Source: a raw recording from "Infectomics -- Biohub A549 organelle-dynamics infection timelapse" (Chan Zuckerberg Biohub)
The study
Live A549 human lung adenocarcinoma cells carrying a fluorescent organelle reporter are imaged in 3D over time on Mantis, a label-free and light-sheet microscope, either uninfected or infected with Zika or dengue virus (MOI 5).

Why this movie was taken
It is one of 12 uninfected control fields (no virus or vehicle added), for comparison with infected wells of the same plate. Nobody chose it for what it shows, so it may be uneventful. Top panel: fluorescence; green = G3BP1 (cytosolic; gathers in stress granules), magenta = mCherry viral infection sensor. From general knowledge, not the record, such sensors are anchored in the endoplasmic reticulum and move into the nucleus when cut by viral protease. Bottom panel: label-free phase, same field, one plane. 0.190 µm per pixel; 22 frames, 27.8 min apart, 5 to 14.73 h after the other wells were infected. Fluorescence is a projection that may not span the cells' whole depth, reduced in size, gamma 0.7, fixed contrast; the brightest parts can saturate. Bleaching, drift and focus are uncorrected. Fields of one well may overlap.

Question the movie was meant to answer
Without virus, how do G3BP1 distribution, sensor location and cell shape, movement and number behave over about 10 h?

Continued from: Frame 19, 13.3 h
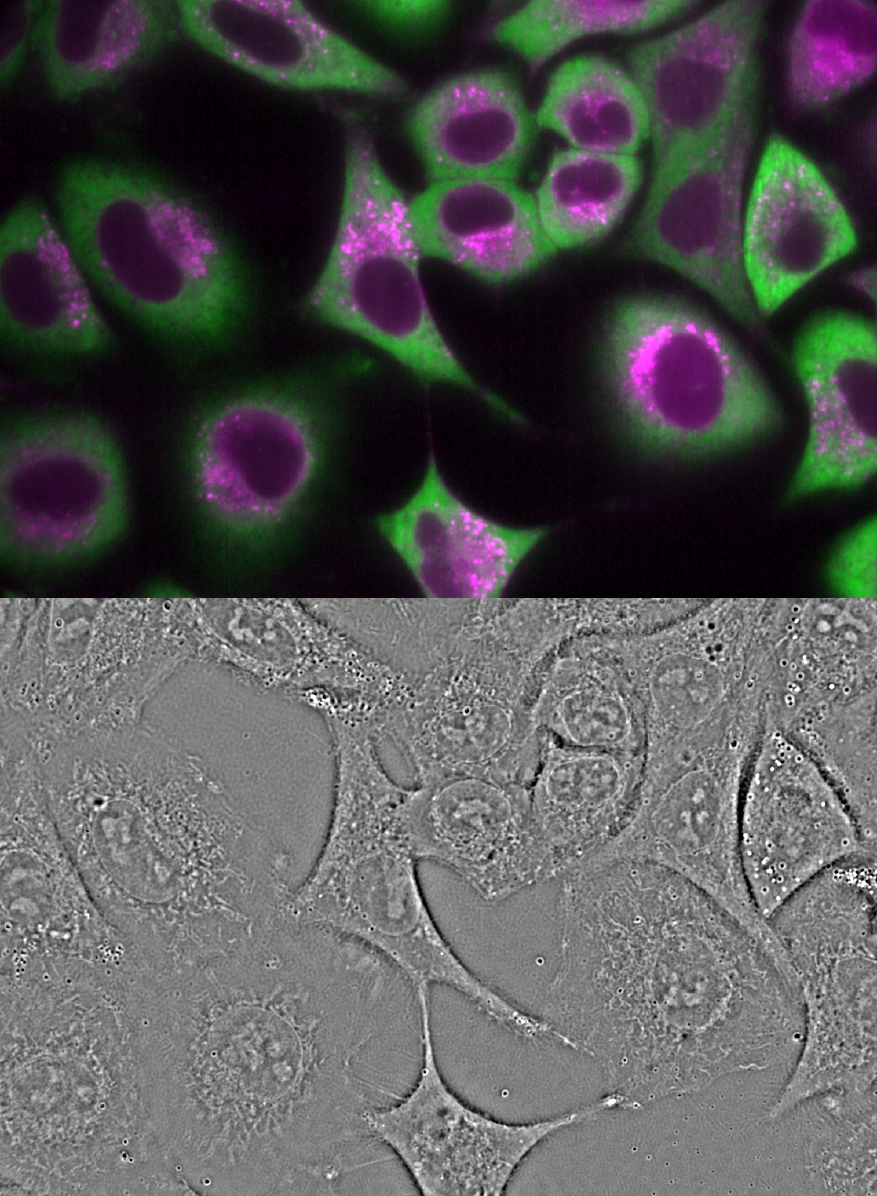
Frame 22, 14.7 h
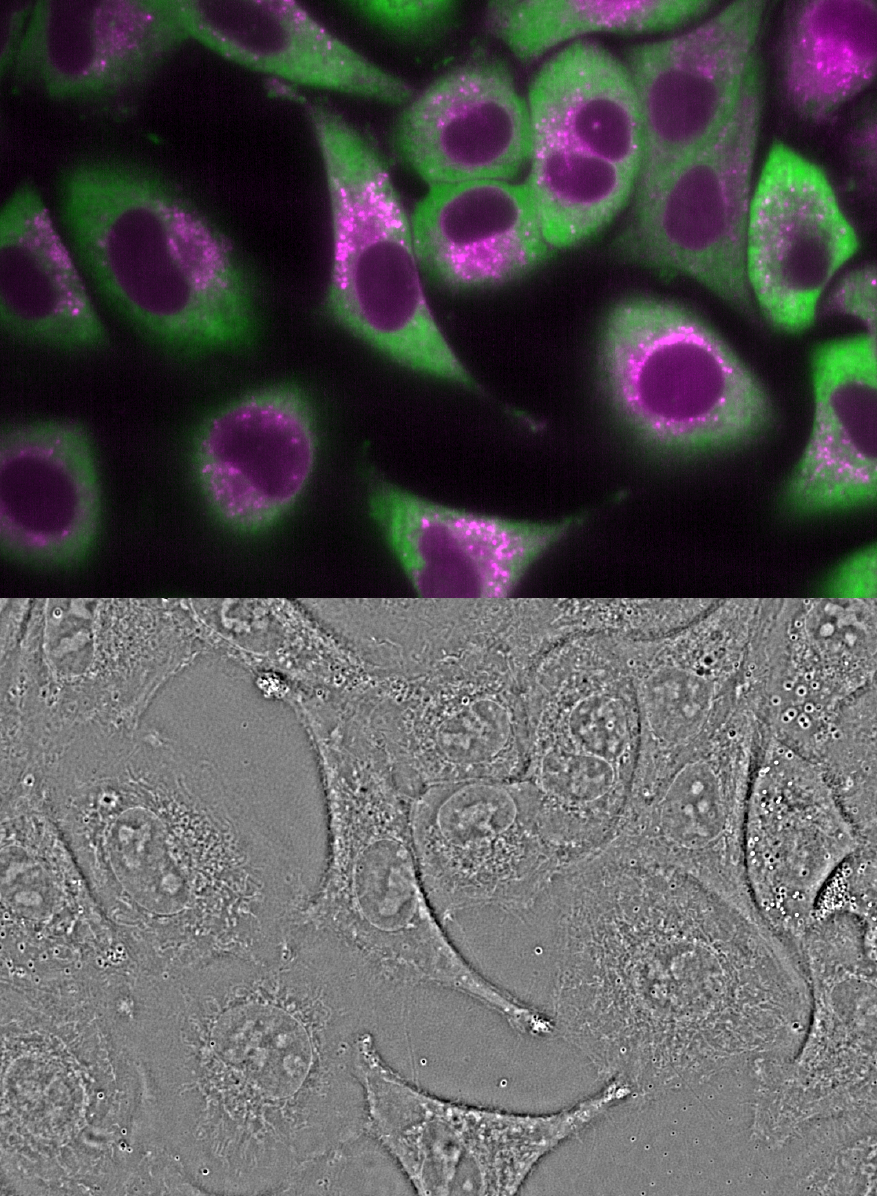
The second pair of daughters probably fuses back into one binucleate cell because its cleavage furrow regresses. At 13.3 h a notch and a full-width seam poor in G3BP1 still separate them, but by 13.8 h both have gone. By 14.7 h two closely apposed nuclei share one smooth outline and seemingly continuous G3BP1-filled cytoplasm. The thin bridge linking daughters was probably never cut; one daughter overlapping the other is less likely. A speck carrying both reporters sits inside one of the nuclei, perhaps membrane and cytoplasm trapped as the envelope closed. The first pair keeps its seam.

The wedge cell loses its strand to the lower cell by 13.8 h, and that cell's peak relaxes into a concave edge stretched between two corners, as expected when tension is released. The wedge cell seals its gap with the first pair and slims, but its nucleus stalls, perhaps because its bulb-tipped tail remains attached.

In the broad cell facing the wedge cell across open substrate, the nucleus rounds and sensor puncta encircle it more evenly. G3BP1 shows no clear granules and nuclear sensor signal stays low, far below the bright nuclei of a dengue-infected well of the same plate, so even apparent division failure does not mimic infection here.

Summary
These subconfluent A549 cells move, pull on one another and divide while keeping G3BP1 almost entirely dispersed in the cytosol, as expected when translation is not stalled. The wedge-shaped cell extends competing protrusions from 5.0 to 12.4 h with little net movement. Its body advances at about 12.9–13.3 h, after its upper arm reaches a second neighbour, and it then slims and stalls with its tail still extended. The elongated cell below moves farther, roughly 40 µm in all and fastest at 8.2–8.7 h. Shared strands and peaked margins suggest the two pull on each other, probably through actomyosin tension at adhesions.

Four cells enter mitosis. The dim spread cell is in mitosis by 9.6 h, pulled in but not rounded, and has daughters by 10.1 h. A sensor-bright cell at the field edge loses its nuclear outline by 10.6 h and has a re-formed nucleus by 11.5 h. The presumed sisters follow, one in anaphase at 11.5 h and the other rounded at 11.9 h. The second sister's furrow appears to regress by 13.8 h, leaving a probable binucleate cell. The sensor remains largely in perinuclear puncta, which probably partition unequally in one division.

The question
This field answers the question partly. G3BP1 stays diffuse from 5.0 to 14.7 h, including through mitosis. The clearest exception is a lone dot in one cell's nuclear hollow from 5.0 h, fading after about 7.8 h and unlike scattered stress granules. Brightness changes around division probably follow cell shape and imaged depth, since some non-dividing neighbours also dim at 11.0 h. The sensor stays mainly perinuclear over a weak nuclear signal. Nuclear gains after division are small, about a fifth at 10.6 h, and with the streaks at 13.3 h probably reflect envelope reassembly or overlying membranes; nuclei in a dengue-infected well of the same plate become several times brighter. Cells reshape constantly, but few travel far. Three mitoses in full view add three cells by 12.4 h, probably only two net by 14.7 h; the edge cell's second daughter is out of view, and I saw no clear death. One field cannot give rates, small granules could be missed, and nothing here shows that G3BP1 would respond to stress.

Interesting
1. The second sister probably failed cytokinesis: its G3BP1-poor seam is lost after 13.3 h and two nuclei share one outline at 14.7 h, while the first pair keeps its seam. This could make cells tetraploid without virus, or reflect light stress or reporter expression. Confidence is moderate, since overlap is possible. Membrane and midbody markers in 3D, compared with unlabelled or less illuminated cells, would test it.

2. The adjacent sisters divide about half an hour apart (11.5–12.4 h), perhaps because they inherited similar cell-cycle timing. The timing is clear, but kinship is a guess and chance is possible. Longer lineage tracking with a cell-cycle reporter, comparing sisters with unrelated neighbours, would test it.

3. The wedge cell advances (12.9–13.3 h) only once its upper arm meets other cells, though its earlier contact with the lower cell did not move it. Contact at the front may anchor a protrusion that bare substrate cannot hold. Confidence is low from one event, and it touched both the elongated cell above and a new daughter. Cutting each contact by laser, mapping traction forces or depleting cadherin would test it.

